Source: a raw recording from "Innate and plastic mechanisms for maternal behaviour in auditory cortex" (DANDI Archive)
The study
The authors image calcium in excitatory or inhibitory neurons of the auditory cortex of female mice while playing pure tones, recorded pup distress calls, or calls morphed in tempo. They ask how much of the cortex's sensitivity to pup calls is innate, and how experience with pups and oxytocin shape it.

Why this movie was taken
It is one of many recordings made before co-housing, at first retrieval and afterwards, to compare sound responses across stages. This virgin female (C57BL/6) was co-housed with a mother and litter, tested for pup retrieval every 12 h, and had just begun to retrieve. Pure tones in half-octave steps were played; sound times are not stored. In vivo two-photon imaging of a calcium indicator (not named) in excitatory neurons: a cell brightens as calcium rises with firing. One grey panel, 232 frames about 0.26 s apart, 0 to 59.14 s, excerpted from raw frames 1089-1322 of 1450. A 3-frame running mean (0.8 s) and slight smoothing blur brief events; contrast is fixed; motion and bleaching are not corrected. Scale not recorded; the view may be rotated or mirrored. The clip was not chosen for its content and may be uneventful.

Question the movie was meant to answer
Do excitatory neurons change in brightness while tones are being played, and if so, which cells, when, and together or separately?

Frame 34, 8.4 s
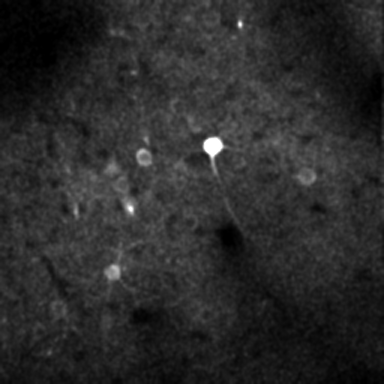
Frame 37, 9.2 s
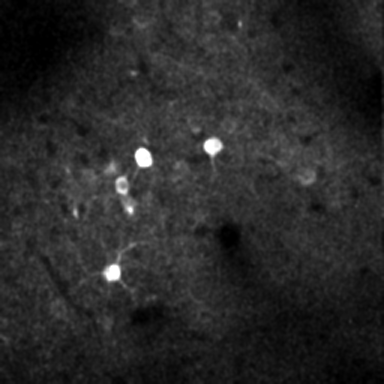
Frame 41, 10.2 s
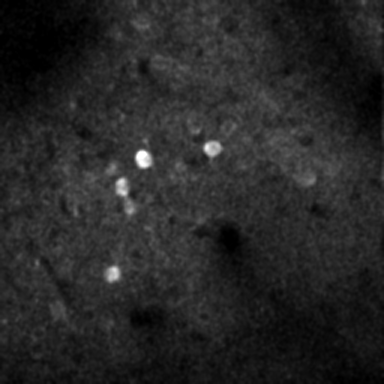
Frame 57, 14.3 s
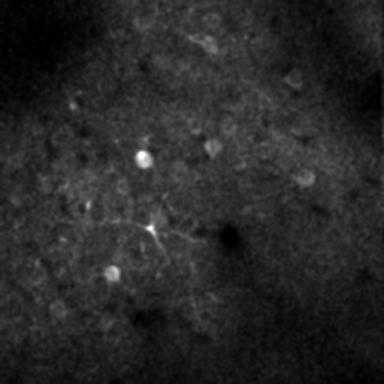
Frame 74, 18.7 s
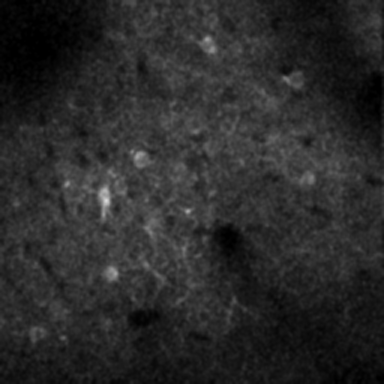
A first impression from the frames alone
The local group's main onsets fall close to a 10-second grid, with a partial event on the apparently missing beat. Seen: the round left neighbour rises steeply at about 8.7, 19.1, 38.9 and 48.7 s, giving gaps of roughly 10.4, 19.8 (twice 9.9) and 9.8 s. It is only a faint ring near 29-30 s, but the lower-left cell bursts at 29.4-30.0 s and a short left-side process is lit at 30.2 s. The neuropil rises again at 59 s. The summary said the neuropil rises follow no regular interval; that holds for all rises pooled but may hide a regular subset. Inference: the rhythm could be a repeating stimulus cycle, a slow arousal or network oscillation, or slow vascular or tissue motion near 0.1 Hz. Only four or five cycles are present. The pattern was found after the fact, and off-grid events exist (5.6, 12.3, 53 and 57 s), so chance is a real possibility.

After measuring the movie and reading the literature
Neuron group fires roughly every ten seconds, unproven
In one minute of recording from a mouse's hearing cortex, a small group of nerve cells lit up together four times at moments that fit a ten-second beat, but the fit is no better than chance allows once other beats are considered, and a repeating sound schedule is a possible cause that could not be checked.

The tests that would settle this could not be run: sound times are not stored, and only 232 of 1,450 raw frames are at hand. The period test that could be run does not reach significance when the period is left free.

While tones were played, a handful of excitatory cells and neurites left of the central neuron brightened together. The most visible cell rose most steeply at 8.58, 19.07, 39.04 and 48.51 s, and two to four of its four neighbours rose with it each time. These are real calcium events, with fast onsets and slow decays that survive motion correction. All four multi-member bursts fit a beat of about 9.98 s, the first cell to roughly one frame, so the reader's timing is right.

That a beat runs through the minute is not established. Four of six predicted beats are filled. At 28.8 s one of five members fired, a second late; at 58.7 s, in a shortened window, none did though the neuropil rose. Some group onset lies within 1.1 s of 35% of all times, so the partial event says little, and four group onsets fall off the four filled beats. Three of eight whole-field bursts are off the grid. The neuropil has no ten-second correlation. Against surrogates that keep synchrony, the group gives p=0.026 for a fixed 10 s and p=0.077 for a free period; the whole field gives p=0.80. Averaging cannot create such spacing, but a short excerpt makes chance fits easy.

Could the sounds set the beat? In camera frames, onsets in three pure-tone recordings from three mice cluster modulo about 40 frames (10.24 s; p=0.002-0.004), even without this group (p=0.03), and three pup-call recordings do not (p=0.93). A control shows the test would usually detect a lock of half the clusters, but not of 30%. Against this, scanning all periods gives p=0.075, strict thresholds give 0.05 and 0.14, only one of the other two tone recordings is significant alone, and the preferred moments differ by up to about two seconds between mice, loose for a tone response. It is a lead, not a demonstration.

I judge irregular bursting of a synchronous group likeliest (48%), a tone or trial schedule second (38%), an intrinsic or arousal rhythm third (11%), artefact last (3%). The cause is untested. Recurring coactive groups (PMC8376248) and sparse sound responses (PMC2214813) are known; only the spacing would be new. The source paper could not be opened. The decisive test is to predict bursts in the remaining raw frames at 39- and 40-frame spacing and compare them with the stimulus log.

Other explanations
1) Repeating tone or trial schedule of about 40 frames, about 38%. For: pooled results above; mean phases within about 9 of 40 frames (6.2, 0.8, 37.5); neuropil rises pooled p=0.037 in tone movies, 0.69 in pup-call movies. A positive control detects the lock in 97% of cases if half the clusters are locked, 59% if 30% are, so the pup-call negative excludes strong locking only. Against: all-period scan p=0.075; strict thresholds p=0.05 and 0.14; phases spread over about 2 s, too loose for short tones locked to one frame; the pooled peak is at 40.5, the main group at about 39 frames; the left neighbour leaves residuals up to about 0.8 s on a 10.24 s grid (hand arithmetic); 910 raw frames is not a multiple of 40; sound times are not stored.
2) Slow arousal or network oscillation near 0.1 Hz, about 11%. For: documented 0.1 Hz power in gamma envelope and arterioles (PMC7758068). Against: no neuropil autocorrelation at 10 s. Arousal unrecorded.
3) Vascular or tissue motion, about 3%. Against: displacement autocorrelation -0.08 to -0.10 and dark areas 0.17 and 0.03 at 10 s (a crude vessel measure); large, fast-rising, slow-decaying events in individual cells. For: the 0.17 is weakly positive.

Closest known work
Nearest: PMC8376248 (passages opened): recurring coactive ensembles in spontaneous and evoked two-photon data. Same: a sparse group firing together repeatedly. Differs: visual cortex; the passages read give no 10 s rhythm. Left as new: only the unproven ten-second spacing.
PMC7758068 (passages opened): 0.1 Hz power in gamma envelope and arterioles; same time scale, but not a sparse cell group. PMC2214813 (passages opened): sounds, tones among them, typically elicit high firing in under 5% of auditory cortex neurons at any instant; same sparseness, rat electrophysiology. PMC11383378 (passages opened): mouse auditory cortex imaging with tones 2 per octave at randomised 6-8 s; multi-second tone intervals are in use, but another lab and protocol. PMC8387235 (passages opened): tones at 0.5-1 Hz, for electrode localisation only.

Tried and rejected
Independent circular shifts per ROI gave p=0.01 near 10 s, rejected because that null destroys synchrony among cells. Neuropil autocorrelation and displacement: no 10 s peak. Pooled periods of 20, 25, 30, 50, 60 frames: no excess; 10 frames p=0.065; 39 frames strength 0.058. At threshold 6 the three pure-tone pairs give p=0.055, 0.018, 0.011; at threshold 10, p=0.036, 0.14, 0.51. The group's five-ROI mean has autocorrelation 0.30 at 10.2 s but only 0.01 at 20.5 s, as expected from a beat with one missing but also from chance. The 40-frame value was picked before the cross-movie phases were seen, but after the first reader's 10 s claim and from a rough match, so it is not a clean prediction.

